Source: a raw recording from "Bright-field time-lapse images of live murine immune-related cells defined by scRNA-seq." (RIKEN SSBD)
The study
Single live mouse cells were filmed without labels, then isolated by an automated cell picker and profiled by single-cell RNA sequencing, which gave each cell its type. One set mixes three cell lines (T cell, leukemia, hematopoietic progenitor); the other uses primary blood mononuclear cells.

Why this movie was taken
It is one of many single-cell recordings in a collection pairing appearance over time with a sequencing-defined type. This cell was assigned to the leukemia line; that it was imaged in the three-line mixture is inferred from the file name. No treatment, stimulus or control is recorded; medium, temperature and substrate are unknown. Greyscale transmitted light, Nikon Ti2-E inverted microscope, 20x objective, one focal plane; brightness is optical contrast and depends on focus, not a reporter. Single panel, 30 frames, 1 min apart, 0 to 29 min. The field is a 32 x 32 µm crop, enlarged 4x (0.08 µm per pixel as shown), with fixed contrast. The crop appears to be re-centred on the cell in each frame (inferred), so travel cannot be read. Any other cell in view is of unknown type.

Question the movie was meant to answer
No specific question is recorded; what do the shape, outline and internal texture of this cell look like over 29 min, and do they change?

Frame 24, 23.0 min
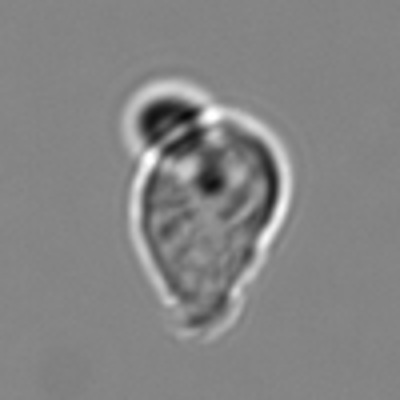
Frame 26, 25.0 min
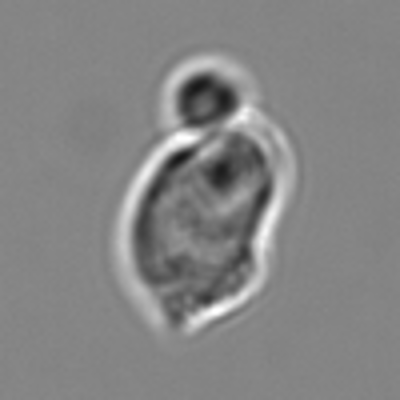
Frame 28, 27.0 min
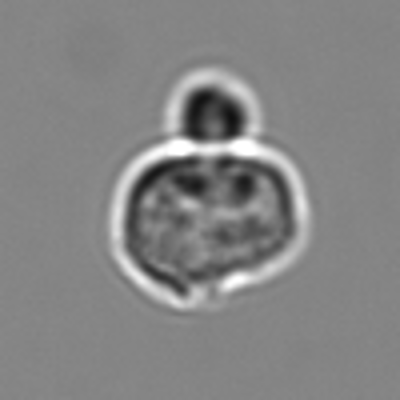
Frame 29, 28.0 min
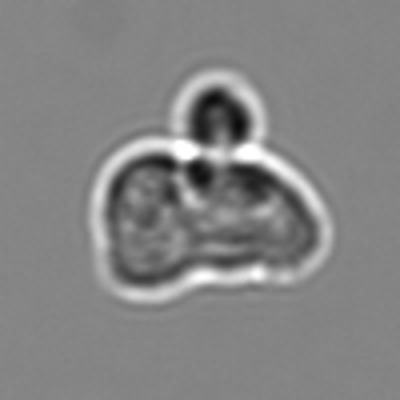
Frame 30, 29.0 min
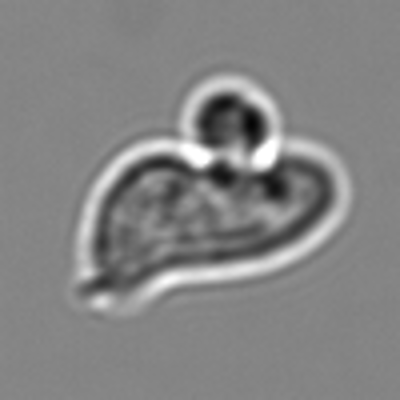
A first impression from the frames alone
A faint background shadow slides from front side to rear side, a possible fixed reference showing that the cell travels front-first. The notes say travel cannot be read because the crop is re-centred. From about 23 min, however, a very faint, round, defocused shadow is visible beside the cell. By eye it moves past the cell in one consistent direction, across most of the field, until it nears the opposite border at 28 to 29 min. The steps look largest from 23 to 25 min, when the long-lived front points the other way, and smaller after that front is withdrawn. If the shadow is dirt on the substrate or optics, the cell moved several micrometres per minute in the direction of its front and slowed when the front was lost. Leukocytes are known to crawl at such rates. A drifting particle or stage correction is the main alternative, and the shadow is near the contrast limit.

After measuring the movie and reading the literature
Camera dirt reveals the leukemia cell's hidden travel
A faint sliding spot and the grey background pattern keep one place on the camera while the cropping window follows the cell, so they show that this one mouse leukemia cell moved across the camera field, in its last 17 minutes always with the attached body behind, though flow or stage movement carrying it is not excluded.

First, what could not be tested: there is no uncropped field, stage log or neighbouring cell, so motion of this cell cannot be separated from stage motion or flow. The two round cells opened for comparison both drift at times: 25 µm net in 6 min for a T cell, and mostly 8-12 µm/min late in a progenitor movie.

The movie follows one mouse leukemia cell in a window that keeps it centred, so its travel seemed lost. The first reader saw a faint shadow slide past from 23 min. It is real, in 7 of 7 frames from 24 to 30 at 5.6-7.4 SD, and passes from the front side to the side of the attached body, fast for two minutes and slower after. Re-centring of the crop produces this apparent sliding. The plain background carries a faint mottle that registers in 29 of 29 intervals, and with the shadow masked it moves with the shadow in 6 of 6 intervals to about one pixel. Both therefore hold one place in the camera frame, which practically excludes a drifting particle.

The shadow is probably instrument dirt. Movies from two other plates share mottle (r 0.82 outside the spot) and a similar spot at one camera position within half a pixel. That this movie's spot is the same kind of object is inferred. Pixel locking supports it only weakly, because a control shows that the estimator compresses true shifts.

The mottle gives the whole path: until 12 min the cell wanders (net 9.6 µm); from 12 to 29 min it covers 53 µm net at a median 3.8 µm/min, with two steps near 10. The heading points away from the attached body in 8 of 12 early and 17 of 17 late steps. The split was made after seeing the data, but others give similar values. Heading and polarity turn together over many minutes, from upper right to bottom. A rotated path does as well with p 0.032 overall, but 0.137 in the late phase alone; minute-by-minute turns do not correlate, and late front length does not predict step size. Polarity does not clearly lead motion. A front measure independent of the attached body aligns more weakly here and in 1 of 3 other leukemia movies. Front-first crawling is the best reading, at about 65%, for this cell only.

Migration of polarised leukemia cells with a rear uropod is known; PMC9763939 is nearest. What remains is a practical point: camera-frame paths thought unreadable can be rebuilt from the crops' background. The record has no tracks, and no paper was found.

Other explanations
1. Passive transport by flow or stage movement: about 30% as the main cause. The round T cell moved 25.1 µm net in its first 6 min (steps to 6.9 µm/min), then only 1.6 µm net; the round progenitor, quiet for 12 min, then moved mostly 8-12 µm/min one way. Such episodes match the size of the peak steps here. The large turn of the path together with the slow turn of polarity argues against it, but a flow that also orients the cell is not excluded.
2. Particle on the plate with a still stage: about 12%. It would make the shadow a true substrate mark and strengthen crawling. The cross-plate spot in sibling movies argues for instrument dirt.
3. Free drifting particle: about 3%. It would have to follow the camera mottle to about 1 px in 6 of 6 intervals at constant depth.
4. Crop, averaging or enlargement artefact: the re-centring crop does produce the shadow's apparent sliding; this is the explanation, not a fault. No frames were averaged or dropped according to the record. Fourfold bicubic enlargement cannot create shifts of 8-35 native px. Cell-plus-body centroid jitter inside the crop is only 0.8-0.9 px SD.
5. False registration: not for 23-29 min, where shadow and masked mottle agree; elsewhere it rests on one clear correlation peak per interval.

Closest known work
Nearest: PMC9763939 (opened, passages): human B-cell leukemia lines under agarose; polarised MEC-1 cells with uropods actively migrate, with tracks, speed and confinement ratio. Same: a polarised leukemia cell with a rear pole travels. Differs: human, confined, many tracked cells. It also warns that protrusive activity inflates speed in non-migrating cells, which applies to the early phase here.
PMC7010256 (opened, passages): human CLL cells adopt a leading edge and uropod, some spontaneously; CpG raises polarity and migration. Same polarity scheme, different cells and stimulus.
PMC11520405 (opened, passages): label-free imaging, immune-cell velocities above 10 µm/min. Same speed range, different question.
PMC2808253 (not opened; abstract): lamellipodium in front, uropod behind.
Left as new: only the recovery of camera-frame paths from background in these crops. One search on that idea returned noise-correction and other camera papers, too little to claim novelty.

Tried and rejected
Halo-asymmetry front measure, independent of the attached body: main 0.26-0.36 (rank 1-3 against 28 circular shifts), plate13_70 0.30-0.35 (rank 1-2); no useful alignment in plate14_49 or plate11_9; round T cell none. The drifting round progenitor scored 0.24-0.40 with a null mean near 0.26, so raw cosines mislead under one-way drift.
Claim that the cell is fastest when the front is longest: dropped. Step size and body-to-tip length correlate over the whole movie (rho 0.35 for length before the step, 0.57 after) but not in the late phase (0.11).
Claim that turns are matched minute by minute: dropped.
Pixel locking as strong proof: weakened by the imposed-shift control.
Matching the main background to other movies: one weak candidate (z 5.3, r 0.13), not trusted. A gain-4 sheet was saturated. Cosines undefined at zero steps in a check are not used.

